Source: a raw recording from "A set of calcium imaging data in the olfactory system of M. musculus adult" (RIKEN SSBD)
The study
The authors use in vivo two-photon calcium imaging at several levels of the adult mouse olfactory system, from sensory neurons to mitral/tufted cells, to compare activity during nasal airflow and during odors at several dilutions.

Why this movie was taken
It is one odor trial of a series, propionaldehyde at 1:1000 (dilution inferred from the file name), in a living tracheotomized mouse under artificial sniffing, one cycle per 0.6 s (inferred). GCaMP3 reports calcium, in mitral/tufted cells, probably their dendrites in glomeruli (inferred). Both panels show the same 509 x 509 µm field. Left: fluorescence, gray. Right: dF/F against the mean of 48-53 s; black no change, red +30%, yellow +80%, white +150% or more, blue -25%, cyan -50%. There are 88 frames, 0.429 s apart (3-frame running mean), covering 39.9 to 77.3 s of an 81 s recording. Stimulus times are not recorded; onset near 55 s is inferred from signal timing in sampled trials of the series, and the end is unknown. Motion and bleaching are not corrected. Single sniffs cannot be resolved, and fast flicker or banding may be aliasing.

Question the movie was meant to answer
Does the calcium signal change around the inferred odor time, and if so where, when and in which direction?

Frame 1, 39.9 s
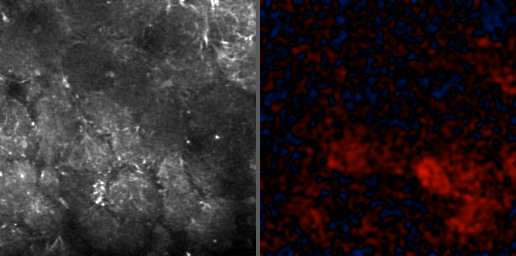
The olfactory bulb surface is at work here, before the inferred odor onset near 55 s. Each rounded domain of neuropil, roughly 70-100 µm across, is probably a glomerulus, where axons of sensory neurons sharing one odorant receptor release glutamate onto the apical tufts of mitral and tufted cells. GCaMP3 brightens when calcium enters those dendrites, so a domain's signal reports the pooled activity of its output neurons, shaped by local inhibitory periglomerular and short-axon cells. Fine branching processes in one bright tuft and mottled neuropil in the others fit dendrites; the darker regions may hold fewer labelled processes or lie at another depth.

Artificial sniffing draws air across the epithelium, and in other work airflow itself adds to sensory-neuron firing and to basal glomerular activity (PMC13116878). The trial asks how propionaldehyde, a short-chain aldehyde, changes that background, by excitation, suppression or both.

The network is not uniformly at its reference level. A few glomerulus-sized patches sit modestly above their own 48-53 s mean, about 20% in the strongest and 10-15% in others, while most of the field shows only fine-grained noise. Such patchiness suggests airflow-driven or spontaneous activity more than uniform bleaching. It cannot be an odor response if the inferred timing holds.

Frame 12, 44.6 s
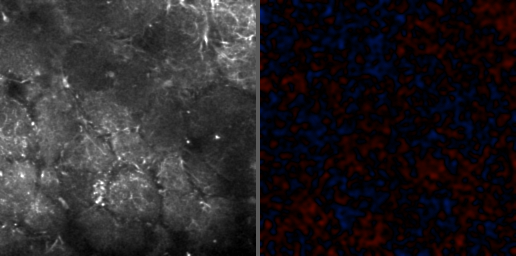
Individual glomeruli are fluctuating on their own before the odor, and the active ones have now quietened. The small domain beside the large, ringed glomerulus, strongest at first at about 20%, loses more than half of its extra calcium signal within about a second. It rises again by itself to about 13% at 42.0-42.9 s and is back near reference by 43.3 s. A domain at the lower left brightens by about 10% around 41.6-42.0 s, and part of the brightly branched tuft is weakly raised, by 5-7%, from about 41 to 42.5 s, so the glomeruli do not share one time course.

Bleaching cannot make a domain rise again, and lateral tissue shift is far too small to produce signals fitted to single glomeruli. The dendrites are probably receiving brief bursts of sensory glutamate, or firing spontaneously, with each glomerulus set by its own receptor input and local inhibition. Airflow could drive this, but aliased sniffs could produce some of the waxing and waning. The weak negative patches are near noise and do not establish inhibition.

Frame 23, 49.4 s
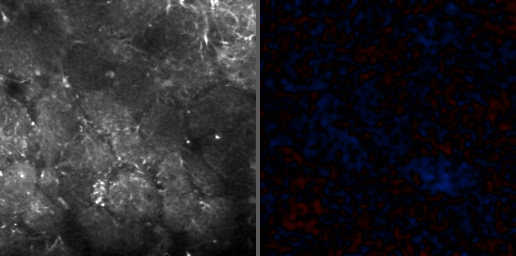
Single glomeruli keep producing brief, separate calcium events before the inferred odor, although these are small. The clearest is in the domain beside the brightly branched tuft: its GCaMP3 signal is at reference at 45.5 s, up by 46.3 s, about 10% above reference at 46.8-47.2 s, still raised at 47.6 s and gone by 48.5 s. Its neighbours do not follow. Two domains on the right side rise more weakly near 47.6 s; the lower one is already back down by 48.5 s.

Such confinement probably reflects a burst of sensory glutamate or dendritic firing within one glomerulus, ended by fading input, local inhibition and calcium clearance. The running mean blurs its true duration.

By 49.4 s the small domain beside the ringed glomerulus and tissue next to it dip coherently by about 5%. This could be local inhibition or reduced excitatory drive. However, this moment lies inside the reference window, so later activity there could raise the mean and make a quiet moment look negative.

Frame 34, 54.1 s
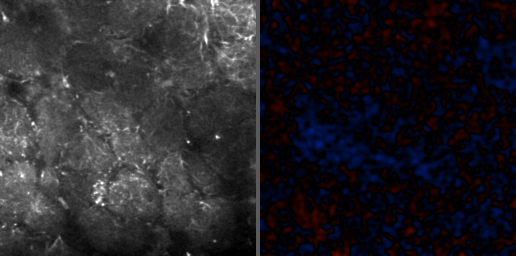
The glomerular layer is still in its pre-odor state, with output dendrites drifting weakly up and down around reference and no sustained response anywhere. The small domain beside the ringed glomerulus recovers from its dip, rises by about 5% at 51.9-52.4 s and is back near or just below reference by 53.2 s. That rise lies inside the 48-53 s window, so it supports the earlier caution: part of the 49.4 s dip may only mean quiet relative to an active mean.

By 54.1 s several neighboring domains, from the left-center toward the ringed glomerulus's neighbor, fall together by about 4%; the brightly branched tuft stays within its noise. A shared loss of airflow-driven input or lateral inhibition could do this; lateral tissue motion is too small. Much of that left-central territory also dipped slightly at 49.4 s and recovered by 50.2 s, so ongoing fluctuation is likelier than early odor suppression. Aliased 0.6 s sniffs would also look like slow waves of about 1.5 s, although the running mean would weaken them strongly.

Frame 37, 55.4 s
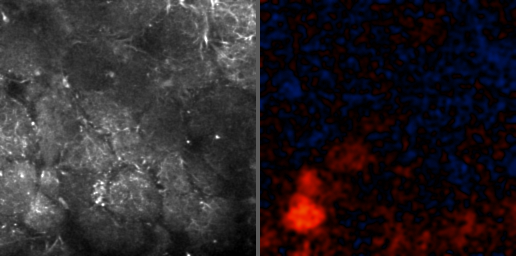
Propionaldehyde has probably reached the epithelium, and a few glomeruli in the lower part of the field now respond far more strongly than in any pre-odor fluctuation. The lower-left glomerulus is only marginally above reference through 54.9 s, then jumps to about 35% by 55.4 s, and its tuft is visibly brighter in raw GCaMP3. The small domain touching it reaches about 23%, and one farther toward the center and one at the lower right rise by about 10%. The large ringed glomerulus barely changes.

The likely cause is receptor-specific: sensory neurons whose receptors bind this aldehyde release glutamate only into their own glomeruli, depolarizing mitral/tufted dendrites so calcium enters. Unequal sizes could reflect receptor affinity or local inhibition. They do not yet establish latency, because each frame is scanned over about 0.4 s and the response grades along one axis of the field, as it would if odor arrived partway through a scan. The running mean also lowers this early amplitude.

The left-central dip has mostly faded, which favors ongoing fluctuation. The brightly branched tuft lies about 5% below reference, too close to its noise to call suppression.

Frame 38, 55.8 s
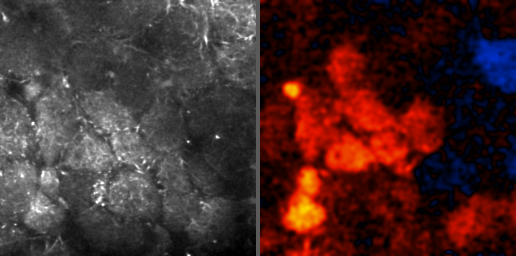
The propionaldehyde response now appears across a whole cluster of neighbouring glomeruli. The lower-left pair strengthens to about 60%, while at least five central and left-central domains, near reference or only faintly raised at 55.4 s, now reach roughly 20-40%. A compact structure about 35 µm across at their upper-left edge jumps to about 65%, perhaps a small or partly sectioned glomerulus or a tufted-cell group. A lower-right domain rises too.

Dark seams between domains, and a ringed glomerulus that stays only weakly raised, suggest receptor-specific drive of mitral/tufted dendrites. The one-frame lag behind the lower-left pair is no evidence that activity spreads or that those receptors are faster: one frame takes 0.43 s to scan, and in a second trial of the same odor in this field the lower-left and central domains rise in the same frame.

Part of the brightly branched tuft now falls about 15%, with a sharp, glomerulus-like border, while its brighter half beside it does not. The tuft is therefore probably two glomeruli. Periglomerular or short-axon inhibition, or lost airflow drive, could explain the fall; lateral tissue shift of under a micrometre could not.

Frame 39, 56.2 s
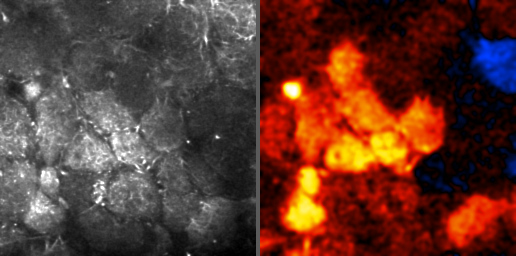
The propionaldehyde response is completing an abrupt onset within glomeruli that had already joined. Two adjoining central domains roughly double, from about 30-40% to 75-80%, approaching the lower-left pair at about 90%. The domains above and beside them reach about 40-55%, and the compact structure about 140%. Dark seams and the weakly raised ringed glomerulus persist, so drive still looks receptor-specific. Most of this ramp is probably the three-frame mean: the central and lower-left glomeruli climb in near-equal increments, as a full-sized jump within a single frame would. What separates glomeruli so far is therefore response strength, set perhaps by receptor affinity and local inhibition, rather than a proven difference in latency.

A hole about 10-15 µm wide stays dark inside one strongly active domain, probably a capillary or an unlabelled cell body among the dendrites.

The suppressed half of the branched tuft falls further, to about -20%, while the brighter half starts to rise, to about +8%. Neighbouring glomeruli thus receive opposite influences from one odor, which fits local inhibition or lost airflow drive in the suppressed one. Most of the upper field is faintly positive.

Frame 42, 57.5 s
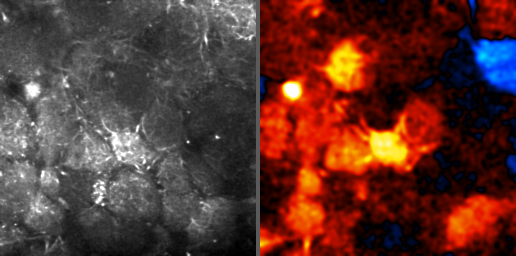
The propionaldehyde response now splits by glomerulus: some domains shut down while others hold. The upper central domain drops from about 60% at 56.7 s to about 10% by 57.5 s, and its right-hand neighbour falls to about 23%. The lower-left pair, near 90% at its peak, declines more slowly, to about 50-60%. The central glomerulus peaks near 105% and holds about 100%, the uppermost domain climbs to about 77%, and the lower-right one persists near 45%.

A shared loss of odor or common indicator decay would not spare neighbours, so each glomerulus probably sets its own duration through receptor-neuron adaptation, presynaptic inhibition or periglomerular GABA. In the quickest domain, calcium entry must have nearly stopped about a second after it began.

As its neighbours fade, thin active processes stand out around the central glomerulus, probably dendrites of its mitral/tufted cells running between domains.

At the branched tuft, two adjoining glomeruli have taken opposite signs across a sharp border: the dimmer one sinks to about -32%, while the brighter one is excited by about 17-20%. The suppression outlasts several neighbours' excitation, and so clean a boundary argues that each has its own dendrites and input.

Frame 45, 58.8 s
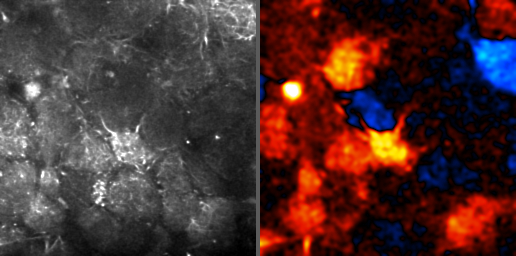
The upper central glomerulus switches from excitation to suppression while propionaldehyde responses continue around it. Its GCaMP3 signal, still about 10% above reference at 57.5 s, crosses reference around 58.0 s and lies about 10-15% below by 58.8 s. Decay of the odor response alone would stop at reference, so its dendrites have probably also lost tonic, airflow-driven or spontaneous calcium entry. Delayed periglomerular or short-axon inhibition, afterhyperpolarization or sensory-neuron adaptation could cause this.

Its right-hand neighbour also loses its excitation, reaching roughly reference with faint negative patches. Active processes from the central glomerulus still border the suppressed domain, which argues for separate dendritic populations and against motion.

The central glomerulus now eases from about 100% to 78%, and the uppermost domain slips to about 64%, a gradual decline suggesting adaptation or growing inhibition. The compact structure stays at or above the 150% display ceiling, so its course there cannot be followed. The suppressed half of the branched tuft holds near -34%, having shown no excitation first, so similar negative signals can have different histories; its brighter neighbour stays excited near 15%.

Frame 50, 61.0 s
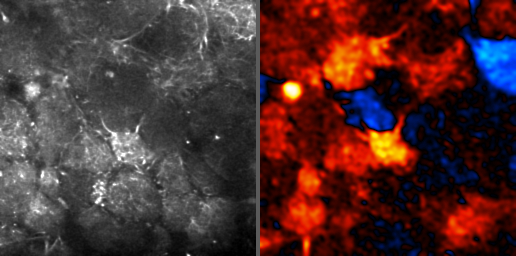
A second, slower wave of activity builds while the established propionaldehyde pattern largely holds. Between the uppermost responding domain and the suppressed half of the branched tuft, a territory near reference until 59.2 s rises steadily from 59.7 s to about 25% at 61.0 s. The increase follows a meshwork of fine processes rather than filling a compact glomerulus, and a thin process beside the uppermost domain, already rising at 58.8 s, more than doubles to nearly 50%. A domain at the top edge starts at about the same time and reaches roughly 20-30%. These are probably mitral/tufted dendrites driven about 4-5 s after odor onset by weak, slow sensory input, network excitation or release from inhibition. In other mice, glutamate onto these dendrites can itself build slowly over repeated inhalations (PMC8059884). Unchanged sharpness in the ringed glomerulus argues against a focus shift.

The uppermost domain eases further, to about 55%, and the central glomerulus to about 70%. The upper central domain and the tuft's dimmer half hold their suppression, near -15% and -33%, so reduced calcium entry is sustained rather than a brief undershoot.

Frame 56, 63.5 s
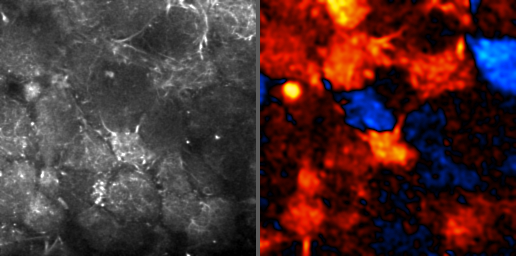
Late responders strengthen while the early propionaldehyde responses run down. At the top edge, the domain at 20-30% at 61.0 s reaches 40-50% by 61.8 s and about 65-80% by 63.1-63.5 s, then levels off, some 8 s after odor onset. The meshwork territory strengthens to 35-40%, the thin process between it and the branched tuft doubles to over 50%, and an upper-left glomerulus about 90 µm across creeps up to about 25%. Meanwhile the central glomerulus slips to about 55%, the compact structure to roughly 105%, and the left-edge domain fades toward reference.

Opposite trends in one field argue against bleaching or a shared change in odor as the sole cause. Probably early glomeruli adapt or gain inhibition, while late ones receive slow, low-affinity input or are released from inhibition; in other mice, higher odor concentration recruits slowly rising glutamate in weakly responsive glomeruli (PMC8059884). An off-response is also conceivable, as the odor's end time is unknown.

The upper central domain and the dimmer half of the tuft stay suppressed. Beside the central glomerulus, the right-hand domain that had been excited earlier sits about 4% below reference and merges with a faint negative patch next to it, a weak effect close to the noise.

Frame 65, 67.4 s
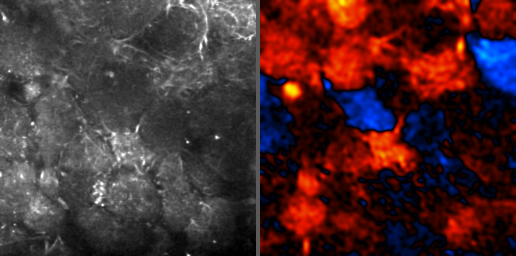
A second glomerulus appears to be swinging from excitation to suppression. The left-edge domain, which had faded to reference except for a negative strip at its upper edge, begins to dip more widely around 64.8-65.3 s and is about 10% below reference across most of its area by 67.4 s. It takes several seconds, whereas the upper central domain crossed within about one. The adjacent compact structure stays near 75-80%, so the loss is local, probably from slowly building inhibition or loss of airflow-driven input through receptor-neuron adaptation.

Most excited domains run down together: the central glomerulus to about 40%, the top-edge late responder to about 50-60%. Falling odor or shared adaptation could explain this, with some bleaching possible, but no abrupt drop marks odor end. The meshwork holds near 35%, the upper-left glomerulus near 25%, and the two established suppressions persist, the tuft's easing slightly to about -28%.

The negative patch beside the central glomerulus has two parts. The formerly excited right-hand domain stays about 4% below reference, whereas the small domain below it rises slightly above reference by 64.8 s and falls back by 67.4 s, so that part is only fluctuating.

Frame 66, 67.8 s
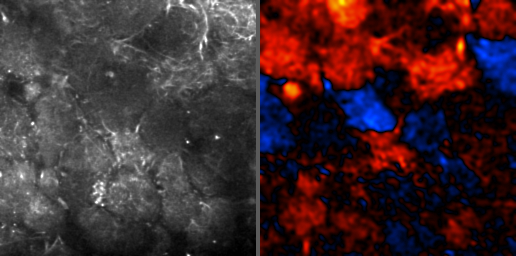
The early propionaldehyde responders now lose calcium together and much faster than before, the first sign of a shared loss of drive. In about 0.4 s the central glomerulus falls from about 40% to 20%, the lower-left pair from about 35% to 17%, the lower-right domain from about 20% to 9%, and the compact structure from about 75% to 55%. The left-central domain slips from faintly positive to about reference. Such synchrony between separate glomeruli fits odor leaving the epithelium, about 12 s after the inferred onset, better than each one adapting alone, and the running mean probably softens the true drop. In a second trial of the same odor a similar joint fall comes within one frame of this time, so it is tied to the stimulus rather than to chance sniff phase.

The top-edge late responder and the meshwork barely change, so motion or bleaching is unlikely to be the cause; their activity may outlast sensory input through network excitation or slow clearance. The suppressed half of the branched tuft climbs in the same frame, from about -28% to -17%, so whatever holds it down is also ending. The upper central and left-edge domains stay suppressed.

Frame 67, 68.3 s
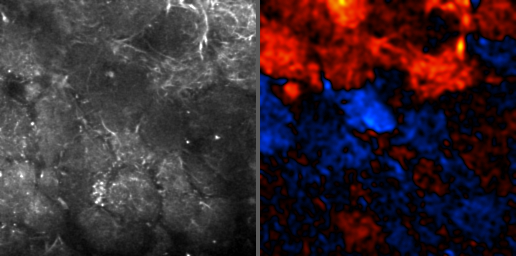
The shared loss of drive runs on, and several early propionaldehyde responders have lost their excitation altogether. The central glomerulus falls from about 20% to scattered weak positives, and the lower-left pair reaches reference. The lower-right domain swings from about +9% to -6%, as weak suppression spreads through the left-central territory. The compact structure drops again, to about 35%. The overlapping running means stretch one abrupt fall over three frames, so this is probably the same event continuing, not a second independent step. Dipping below reference suggests adapted sensory neurons, lingering inhibition or afterhyperpolarization.

The suppressed half of the branched tuft recovers over the same frames, from about -17% to -5%. Its suppression was therefore probably maintained by the odor, either through inhibition driven by other glomeruli or because the odor lowered its own sensory input; in other mice, suppressed mitral/tufted calcium nearly always came with reduced glutamate input, with little evidence for lateral inhibition (PMC8059884). The upper central domain stays suppressed, so its mechanism or recovery rate differs.

The top-edge responder, meshwork and upper-left domains hold their activity, arguing against bleaching or fieldwide motion; slow network excitation or lingering input could sustain them.

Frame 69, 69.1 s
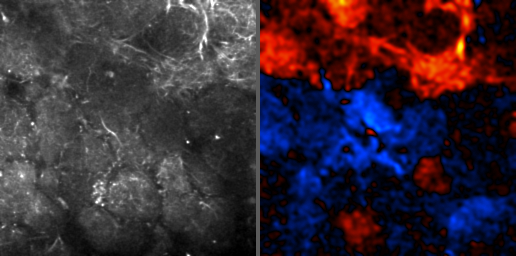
The early responders now undershoot as propionaldehyde drive probably ends. The central glomerulus crosses from weakly positive to below reference by 68.7 s and reaches about -10% at 69.1 s. The thin processes around it, active during odor, stand out at about -20%, consistent with the same mitral/tufted dendrites having changed sign. The lower-right domain deepens to about -14%, and the compact structure has lost almost all its excitation by 68.7 s. Clearance alone would stop at reference, so adapted sensory input, lingering inhibition or afterhyperpolarization probably holds calcium below its airflow-driven level.

The two halves of the branched tuft now exchange roles. The one suppressed during odor climbs through reference by 68.7 s to about +6%, while its brighter neighbour, excited during odor, falls from about 15% to reference. This fits odor-driven suppression being lifted from one and odor-driven excitation from the other, although recovering airflow drive would look similar in the first. The small domain beside the ringed glomerulus rises to 10-15%, perhaps by disinhibition or the spontaneous activity it showed before odor.

The top-edge responder persists near 40-50% and the meshwork strengthens slightly, so their activity outlasts the early responders. The upper central domain remains suppressed.

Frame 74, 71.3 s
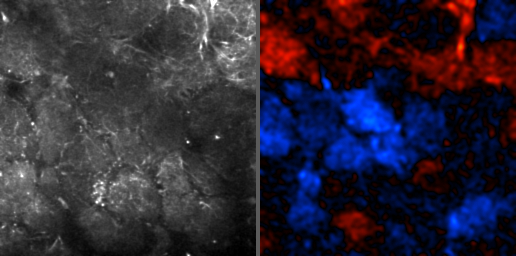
The slow, late wave now winds down while the undershoot in the early responders consolidates. The meshwork falls steadily from about 40% to 13%, and the top-edge responder more than halves, to about 15-20%. Their activity has outlasted the early responders' excitation by a few seconds, consistent with network excitation or lingering input draining away; slow return to baseline after odor is also seen in the glutamate input itself in other mice (PMC8059884). The upper-left domain declines only slightly, to about 23%, so termination is also glomerulus-specific.

Around the central glomerulus, negative signal spreads from thin processes into a filled domain near -20%; the lower-left-central territory deepens too. Continuing decline after excitation has ended favors lost tonic drive or persistent inhibition over indicator clearance. A bright thin process there fades by 70.9 s, through calcium loss or a slight focus shift.

At the branched tuft the exchange completes. The brighter glomerulus, excited during odor, undershoots from about 70.0 s to roughly -9%, like the other early responders. The adjoining one, suppressed throughout the odor, overshoots to about 12% at 69.6 s and is still near 10%. Rebound after withdrawn inhibition, or returning sensory drive, would explain this overshoot, so its recovery is not undone.

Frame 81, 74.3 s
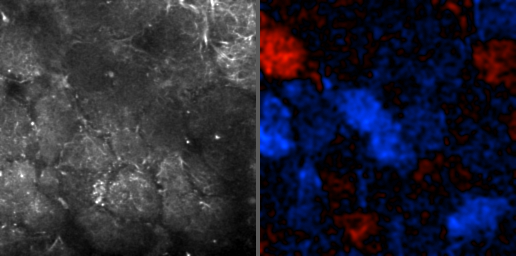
The late wave ends, and the undershoot begins to recover, but only in some domains. The meshwork falls from about 13% to reference or faintly below by 73.0 s, taking the thin process beside the branched tuft and the top-edge responder with it. This slow joint decline fits dwindling network excitation or lingering input.

The lower-left-central negative climbs most of the way back, from about -17% to -2%, and the left-central and lower-left ones recover in part, so some of the undershoot was reversible, probably as inhibition lifted or airflow-driven input returned. The elongated central patch, left-edge domain and lower-right domain stay near -17 to -21%, several seconds after the presumed odor end. Adapted receptor neurons or lasting inhibition could hold them down; bleaching alone would not spare their recovering neighbours.

The upper-left domain holds about 20-25%, so its persistence is local. The rebound in the tuft's formerly suppressed glomerulus wanes to about 5% by 73.4 s, then rises to about 10% at 74.3 s inside the same sharp border, while its brighter neighbour stays mildly negative near -7%. The renewed rise resembles the isolated pre-odor events, as if this glomerulus has regained its own ongoing activity.

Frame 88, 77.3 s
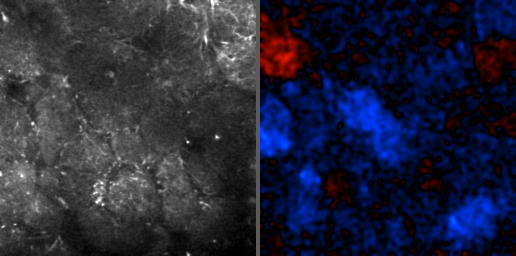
The glomerular layer settles into a mixed state: lasting suppression in some domains, and weak activity in others. The elongated central patch, left-edge domain and lower-right domain stay near -17 to -22%, about 9 s after the presumed odor end. Excited glomeruli lost their GCaMP3 signal within about a second at that time, so indicator clearance cannot explain this; adapted sensory input or prolonged inhibition probably keeps dendritic calcium low. Bleaching may add to the faint negative across the field, about 4%, but not to such bordered patches.

The lower-left pair becomes distinctly negative again, at about -13 to -19%, so recovery there was partial or fluctuating.

A domain below the ringed glomerulus, weakly raised since the odor began, loses its remaining 8% by about 75.6 s. The same late ending occurs in a second trial, so this is probably the close of a long odor-linked response rather than a spontaneous event. Other small changes are out of step: the domain on the ringed glomerulus's right flank peaks near 9% at 76.4 s and fades, and the tuft's rebounding glomerulus reaches reference by 76.4-76.9 s, then rises to about 5% by 77.3 s. These glomeruli can still be activated, by airflow or local firing. The upper-left domain has eased only to about 15-20%, so not all positive activity ended with the presumed odor.

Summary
In each glomerulus, sensory axons sharing one odorant receptor drive mitral/tufted dendrites, while local interneurons restrain them; GCaMP3 reports the resulting calcium. From 39.9 to 54.9 s, single glomeruli fluctuated independently by up to about 20%, probably driven by airflow or spontaneous firing. At 55.4-55.8 s a lower-left pair and a cluster of central domains rose abruptly, reaching about 50-105% (a compact structure, at least 150%); their order within about 0.4 s is not resolved. At the branched tuft, one glomerulus was suppressed from 55.8 s to about -33%, while its brighter neighbour was excited by 15-20%. Responses then diverged: the upper central domain fell below reference from 58.0 s, others slowly declined, and a meshwork and a top-edge domain joined late, from about 60 s. From 67.8 s the early responders fell together within about a second, probably as odor ended. Several then undershot, while the suppressed tuft glomerulus crossed reference by 68.7 s and overshot to about 12%. The late wave faded by 73.4 s, and by 77.3 s lasting suppression coexisted with weak local positive activity. Inhibition and receptor adaptation are inferred, not measured.

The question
Yes: calcium changes near the inferred odor time, in both directions and in glomerulus-sized territories. Increases begin at 55.4 s in the lower left and fill the central and left-central domains by 55.8-56.2 s. Decreases appear in part of the branched tuft from 55.8 s and in the upper central domain from 58.0 s; 61.0 s shows both signs, 68.3-71.3 s shows the undershoot and the tuft's rebound, and 77.3 s the lasting suppression. A second trial of the same odor in this field repeats the map closely during the response, including the suppressions, the late wave and the joint fall near 67-68 s, whereas the pre-odor patterns of the two trials do not resemble each other. The large signals are therefore stimulus-locked, and lateral drift of under a micrometre does not explain them. What remains open is how much is due to propionaldehyde itself: there is no blank, airflow was not varied, odor timing is inferred, and changes of a few percent overlap with pre-odor fluctuation and bleaching.

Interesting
First, two adjoining glomeruli at the branched tuft mirrored each other: one was suppressed during odor and then rebounded, the other excited and then undershot. Odor-driven lateral inhibition could do this, but so could an odor that lowers sensory input to one receptor type; in other mice suppressed mitral/tufted calcium mostly follows reduced glutamate (PMC8059884). I am confident of the pattern, not of its mechanism; glutamate imaging on the same dendrites, or silencing short-axon cells, would discriminate.

Second, the upper central glomerulus switched from about +60% to -10 or -15% within roughly two seconds, deepened to about -25% by 71 s and stayed near -20% to the end. Delayed inhibition, receptor adaptation or loss of airflow-driven input could cause this; imaging sensory axon terminals alongside the dendrites, with and without GABA blockers, would separate them.

Third, the meshwork and top-edge domain began 4-5 s after odor onset, peaked at about 8 s or later and outlasted the early responders by a few seconds. Since the other trial repeats this, it is probably neural: slow network excitation or slowly building, low-affinity input. Varied odor duration and glutamate imaging would test it.

